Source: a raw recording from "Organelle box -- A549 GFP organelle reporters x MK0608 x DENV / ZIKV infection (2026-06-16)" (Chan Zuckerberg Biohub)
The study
Live human A549 lung adenocarcinoma cells carry one GFP organelle marker and one mCherry virus reporter. Wells combine no infection, or infection with the matching virus (dengue or Zika), with MK-0608 (an inhibitor of viral genome replication) or its solvent DMSO. With this marker, uninfected and dengue-infected wells were filmed, each with DMSO or 30 µM MK-0608.

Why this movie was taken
It is one of 16 fields of well C2, dengue with DMSO, in a collection made to compare these conditions; it was not chosen for what it shows. Top left: GFP-TOMM20, mitochondrial outer membrane (maximum projection, which may miss part of the cell depth). Top right: label-free phase, one plane. Bottom left: mCherry pAL40, a dengue infection sensor; from general knowledge, not the record, such sensors sit on the endoplasmic reticulum and enter the nucleus once cut by the viral protease. Bottom right: merge, GFP green, mCherry magenta. Spinning-disk confocal, 0.353 µm per pixel. Four frames at 0, 6, 12 and 18 h after the first frame; filming began a few hours after virus was added, dose not given. Cells can move, divide or detach unseen between frames. Fixed contrast, gamma 0.7, bright parts can saturate; no bleaching, drift or focus correction.

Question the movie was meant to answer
In dengue-infected cells without antiviral, do the sensor's location and brightness, the mitochondria and the cells change over 18 h, and if so when and in which cells?

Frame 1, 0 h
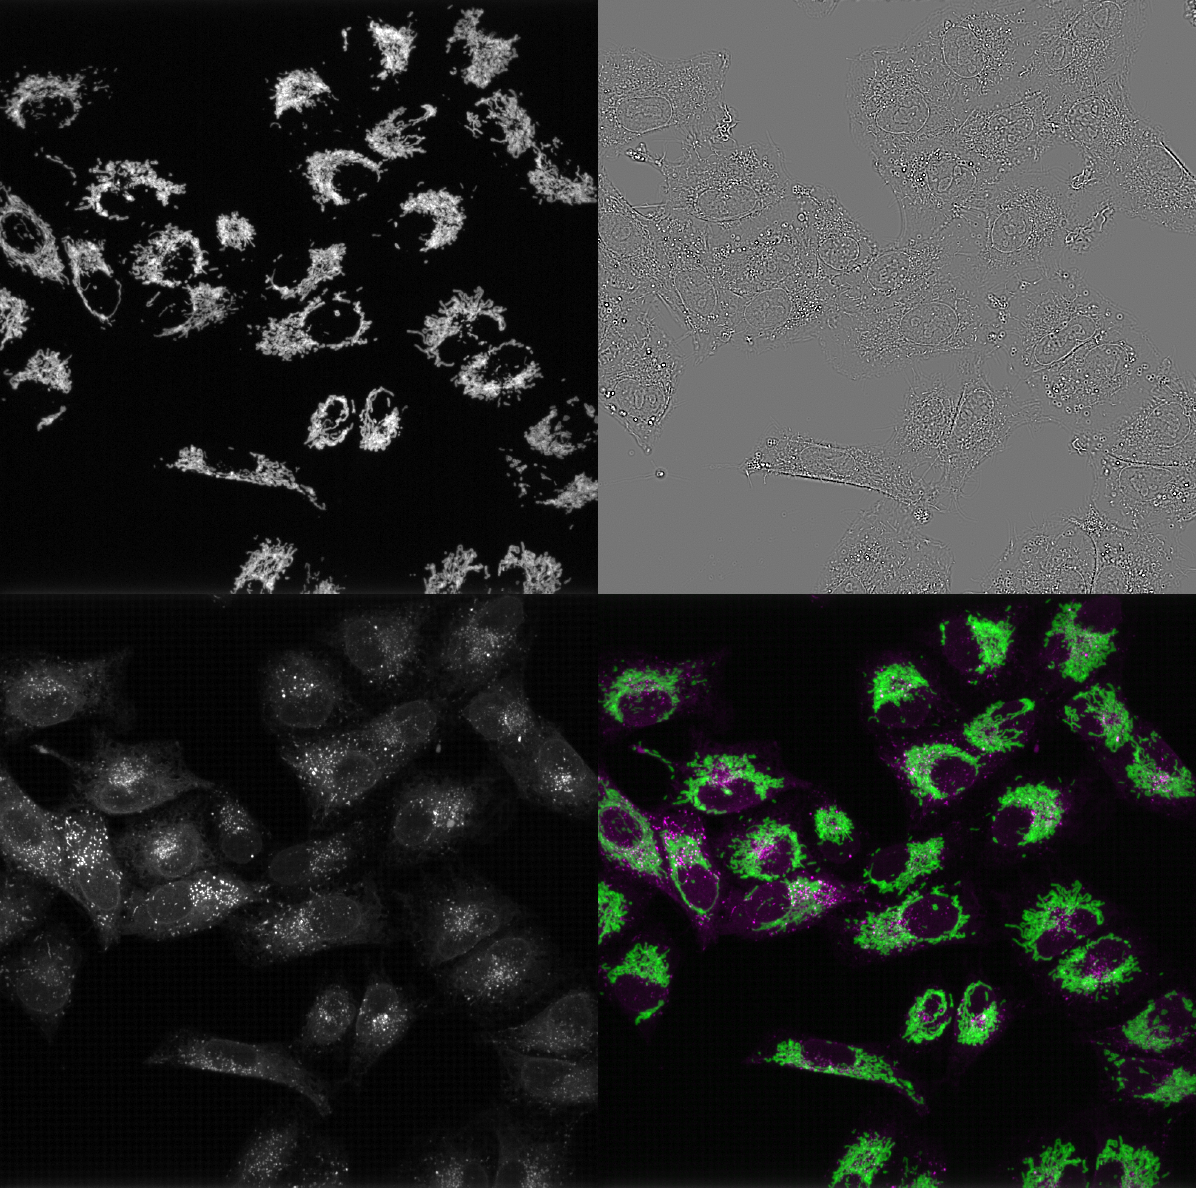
These A549 cells are hosts that dengue may be starting to turn into virus factories. After endocytosis, the viral RNA is translated at the endoplasmic reticulum (ER) into a polyprotein, which the viral NS2B-NS3 protease and host enzymes cut into working parts, and the genome is then copied in ER-derived membrane pockets. DMSO leaves that copying unblocked. The pAL40 sensor should report protease activity by moving from ER to nucleus, while TOMM20 outlines the mitochondria, which supply energy and carry the antiviral adaptor MAVS. Other studies report both elongated and fragmented mitochondria in dengue infection, so either could follow.

At this point the cells look healthy and show no clear protease signal. Nuclei are no brighter than the surrounding cytoplasm in the sensor channel, so the sensor still appears largely uncut, although a few hours may simply be too early. Its bright puncta, dense beside many nuclei and strongest in a few cells, are probably lysosomes holding acid-resistant mCherry rather than viral structures. Mitochondria form tubular networks gathered around or to one side of each nucleus. Phase shows flat, attached cells; one close pair with compact mitochondria may be recent daughters. Sensor level already differs between cells, so each is best judged by its own nucleus-to-cytoplasm contrast.

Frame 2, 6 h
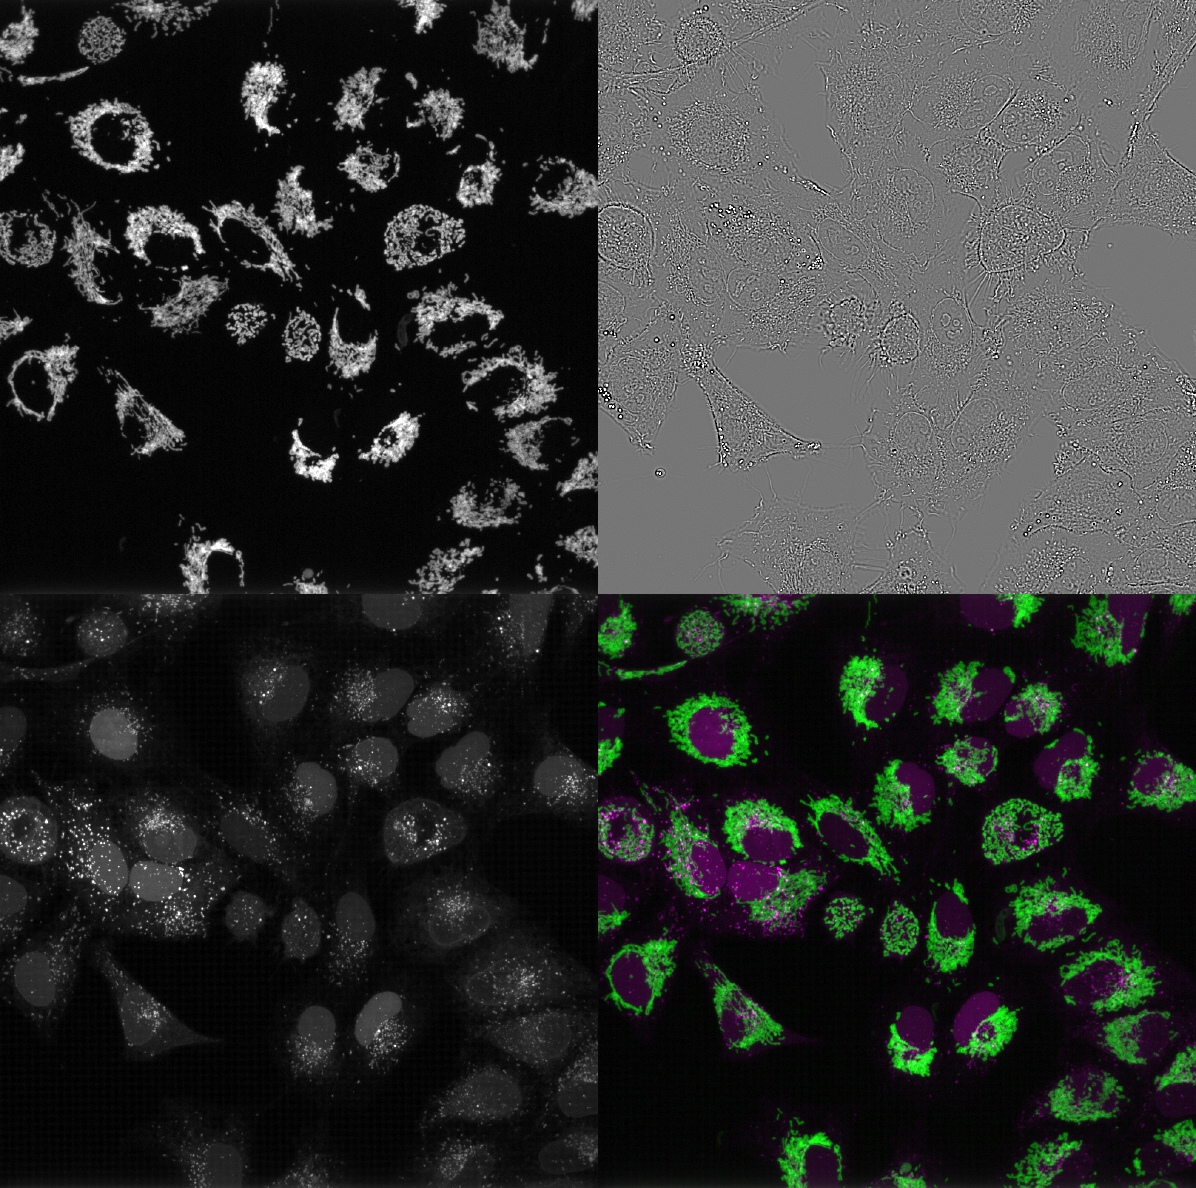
Within these six hours, dengue protease appears to have become active in most of the cells. The sensor now fills many nuclei evenly while the surrounding cytoplasm has dimmed: the typical nucleus has gone from about equal to its cytoplasm to more than twice as bright, so the sensor has moved rather than simply been made in greater amounts. Probably the incoming genomes have been translated and copied, yielding enough NS2B-NS3 at the ER to cut the sensor and free its mCherry part to enter the nucleus. Cells in an uninfected well keep the sensor out of the nucleus at this time, and few have filled nuclei in a field given MK-0608, which fits a dependence on genome copying. The cells are not all in step: an isolated triangular cell, and separately a group along one edge of the field more than 100 µm away, still hold much of the sensor in the cytoplasm, so they may be uninfected, or infected later or less heavily.

Division seems to continue. A few cells are rounded in phase, with mitochondria scattered throughout and the sensor shut out of a central zone where chromosomes would lie, suggesting mitosis, and two small adjoining ones may be new daughters. Sensor location is unreliable there, because the nuclear envelope breaks down. The earlier close pair, probably re-identified, has spread and now has sensor-filled nuclei. Elsewhere mitochondria remain largely tubular, so protease activity has risen without obvious fragmentation.

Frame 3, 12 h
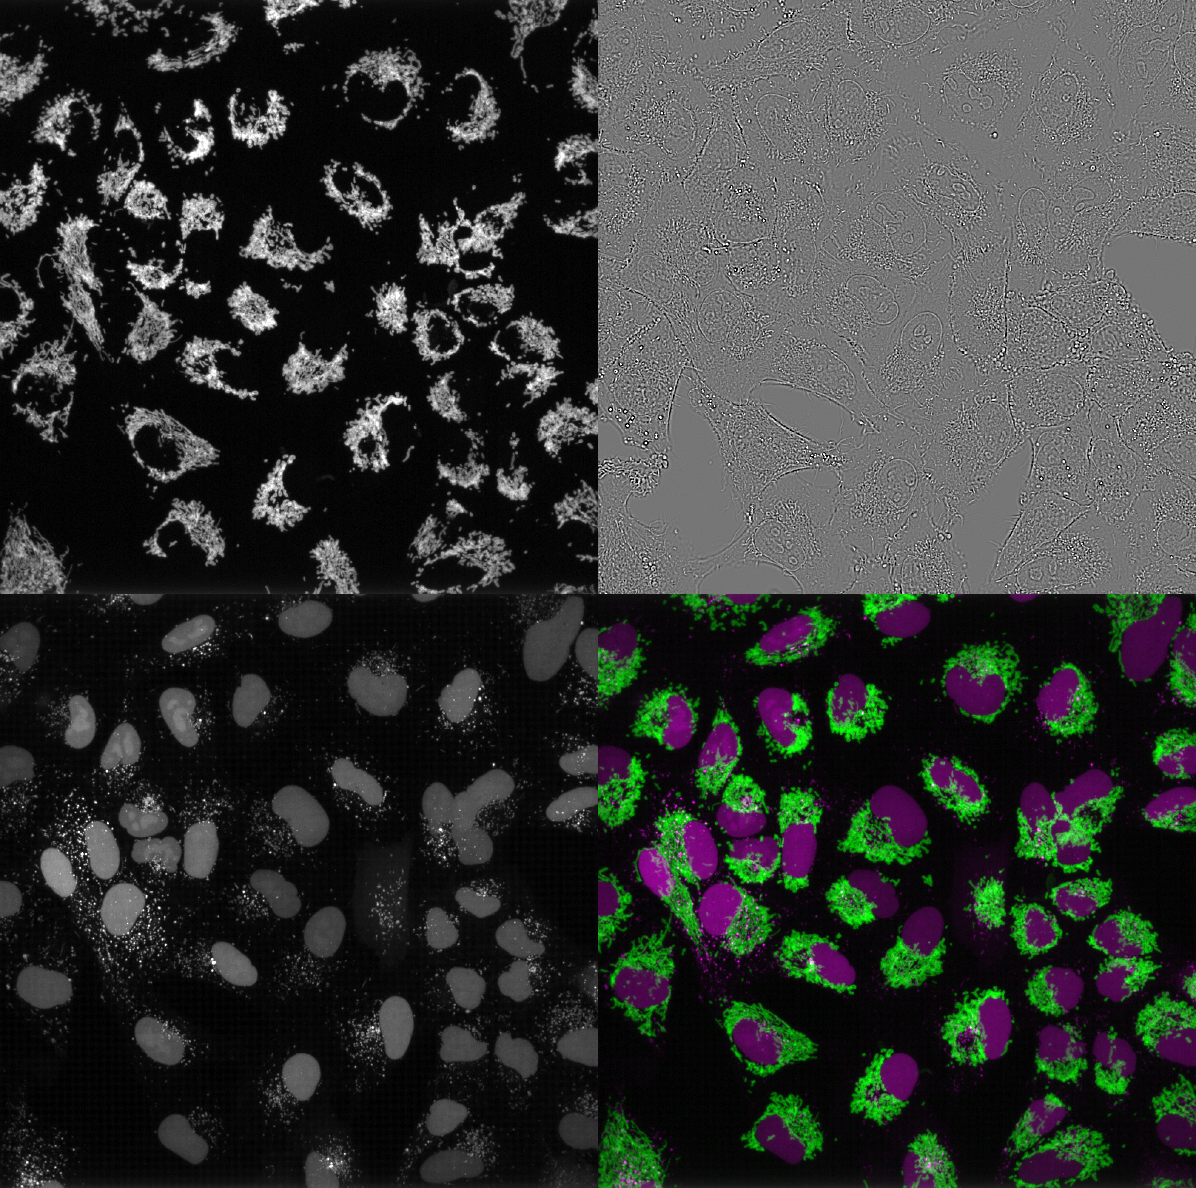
Dengue protease activity has now spread to nearly every cell and has gone further within each one. Nuclei stand out evenly and more brightly, at roughly twice their 6 h level, against a cytoplasm left almost empty except for puncta, so cleavage is probably outpacing the supply of new intact sensor, and freed mCherry is accumulating. The laggards have largely caught up: the triangular cell, probably re-identified, now has a sensor-filled nucleus, which favours later or slower infection over no infection. One dim cell right of centre is different: mCherry fills its whole body faintly and evenly, and no nucleus can be made out in phase or by sensor exclusion. It may be a cell fragment without a nucleus, in which freed mCherry would have nowhere to collect, so it is weak evidence for failed entry.

Many nuclei are indented or kidney-shaped, with mitochondria and sensor puncta gathered in the hollow. In Zika-infected cells replication membranes converge beside the nucleus (PMC10754076), but this movie does not label them, and uninfected cells of this line also have hollowed nuclei with puncta nestled in them, so the normal centrosome, Golgi and lysosome region is enough to explain the basic shape. Mitochondria remain networks, with no clear change in length. Cells are more numerous, with clusters of small nuclei to the right, so infected cells have probably kept dividing; none is clearly rounded now, and death is not evident.

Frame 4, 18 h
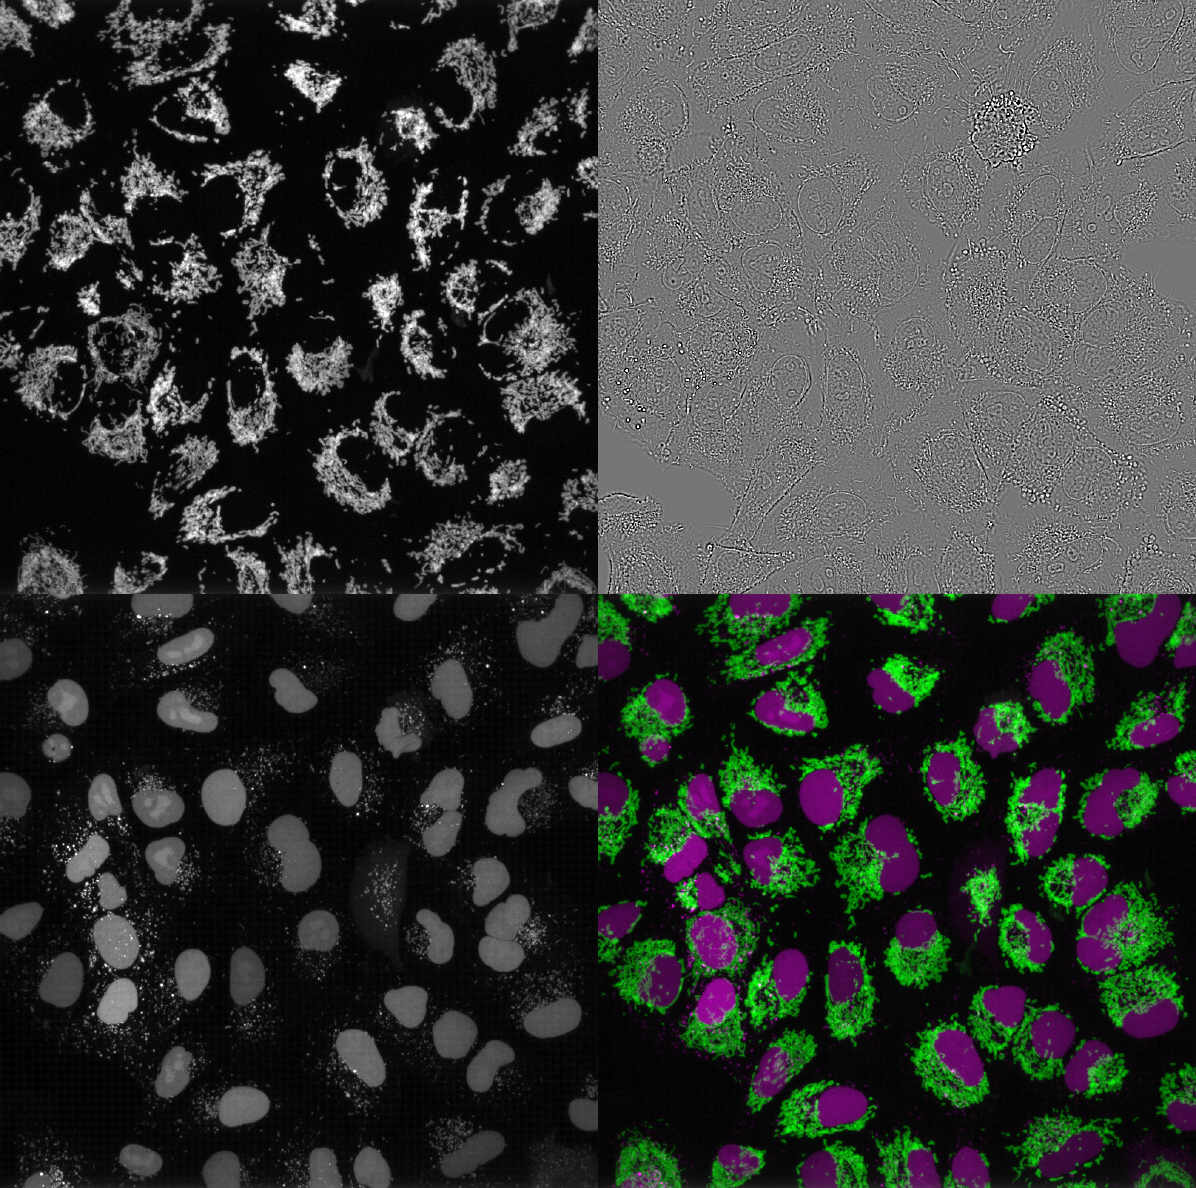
Freed mCherry is still building up in the nuclei, though more slowly. Nearly every cell keeps a sensor-filled nucleus and a dim cytoplasm, and the typical nucleus is about a quarter brighter than at 12 h; probable re-identifications suggest that dimmer nuclei gained most, while the brightest hardly changed. Cutting of newly made sensor therefore probably continues in many cells, while in the brightest it may be near balance with turnover. The dim cell right of centre still has a faint, even fill and no visible nucleus beside positive neighbours, which again fits an anucleate fragment at least as well as failed entry.

One cell toward the top has newly contracted into a thick, granular, blebbing body with compact mitochondria. Its irregular nucleus still holds sensor, which argues against mitosis. It could be dying or detaching, but uninfected cells also round up with blebbed surfaces in this experiment, so it is not clearly virus-induced. A second cell near the upper left is reduced to a small, round, sensor-filled nucleus, about 10 µm across, under a granular patch in phase, and may be dying too. The others stay attached and have spread into some gaps.

Mitochondria remain tubular networks, with neither fragmentation nor lengthening evident. Several curve around hollows beside dented nuclei, as they also do in uninfected cells, so a normal perinuclear compartment could displace them; a contribution from ER-derived replication membranes is not reported by these markers.

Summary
Dengue RNA is translated at the ER, and the resulting NS2B-NS3 protease should cut the pAL40 sensor and release mCherry into the nucleus. At 0 h nearly all cells held the sensor in the cytoplasm and in puncta, so little or no cleavage was visible. By 6 h most nuclei had filled while their cytoplasm dimmed, and other cells lagged, which suggests that infection or protease build-up was unsynchronised. By 12 h almost every nucleus was filled and about twice as bright, including most laggards. By 18 h the pattern held and the typical nucleus was about a quarter brighter again, so freed mCherry was still accumulating, more slowly, with the brightest nuclei near a limit.

The host cells largely tolerated this. Several were rounded at 6 h, probably in mitosis, and the field became more crowded by 12 h, probably through division, though migration may contribute. Mitochondria stayed networked around or beside the nucleus throughout. By 18 h one cell had contracted and blebbed, and another was reduced to a small round nucleus.

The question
The movie answers this well for the sensor: the signal moves from cytoplasm to nucleus between 0 and 6 h in most cells, reaches nearly all by 12 h, and is still brightening at 18 h. Control fields support dengue as the cause. In two uninfected DMSO fields the sensor stayed out of the nucleus for all 18 h. In one dengue field with MK-0608, few nuclei had filled at 6 h, some at 12 h and most at 18 h, so blocking genome copying delayed the signal rather than abolishing it. A similar ER-anchored reporter began moving to the nucleus about 8 h after dengue infection (PMC9640912).

For mitochondria the answer is no clear change: neither fragmentation nor elongation, and curved networks beside hollowed nuclei also occur in uninfected cells. Possible cell damage is limited to two cells at 18 h, and blebbing cells also occur without virus. Six-hour gaps prevent exact onset times and most lineages.

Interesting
1. Many nuclei are kidney-shaped at 12 and 18 h, with mitochondria in or around the hollow. Uninfected cells also show hollows filled with puncta, so a normal centrosome, Golgi and lysosome region can make them; whether infection deepens them is open. Stain dsRNA, NS3, Golgi and lamin, and measure nuclear shape in infected and uninfected wells with a common nuclear stain.

2. A dim cell right of centre has faint, even mCherry and no discernible nucleus at 12 and 18 h. It may be an anucleate fragment filled with freed mCherry; a cell that escaped infection or carries little working sensor is less easily reconciled with the missing nucleus. My confidence is moderate, because phase shows one plane. Stain DNA, viral RNA and NS3 after filming.

3. Some nuclei at 12 and 18 h contain brighter patches. In several at 18 h these lie over nucleoli outlined in phase, so freed mCherry probably gathers there; why only a subset of cells does so is unknown, perhaps differences in cell state or sensor. My confidence is moderate for the location and low for the cause. Inspect single planes with a nucleolar marker, and express the cleaved fragment without virus.

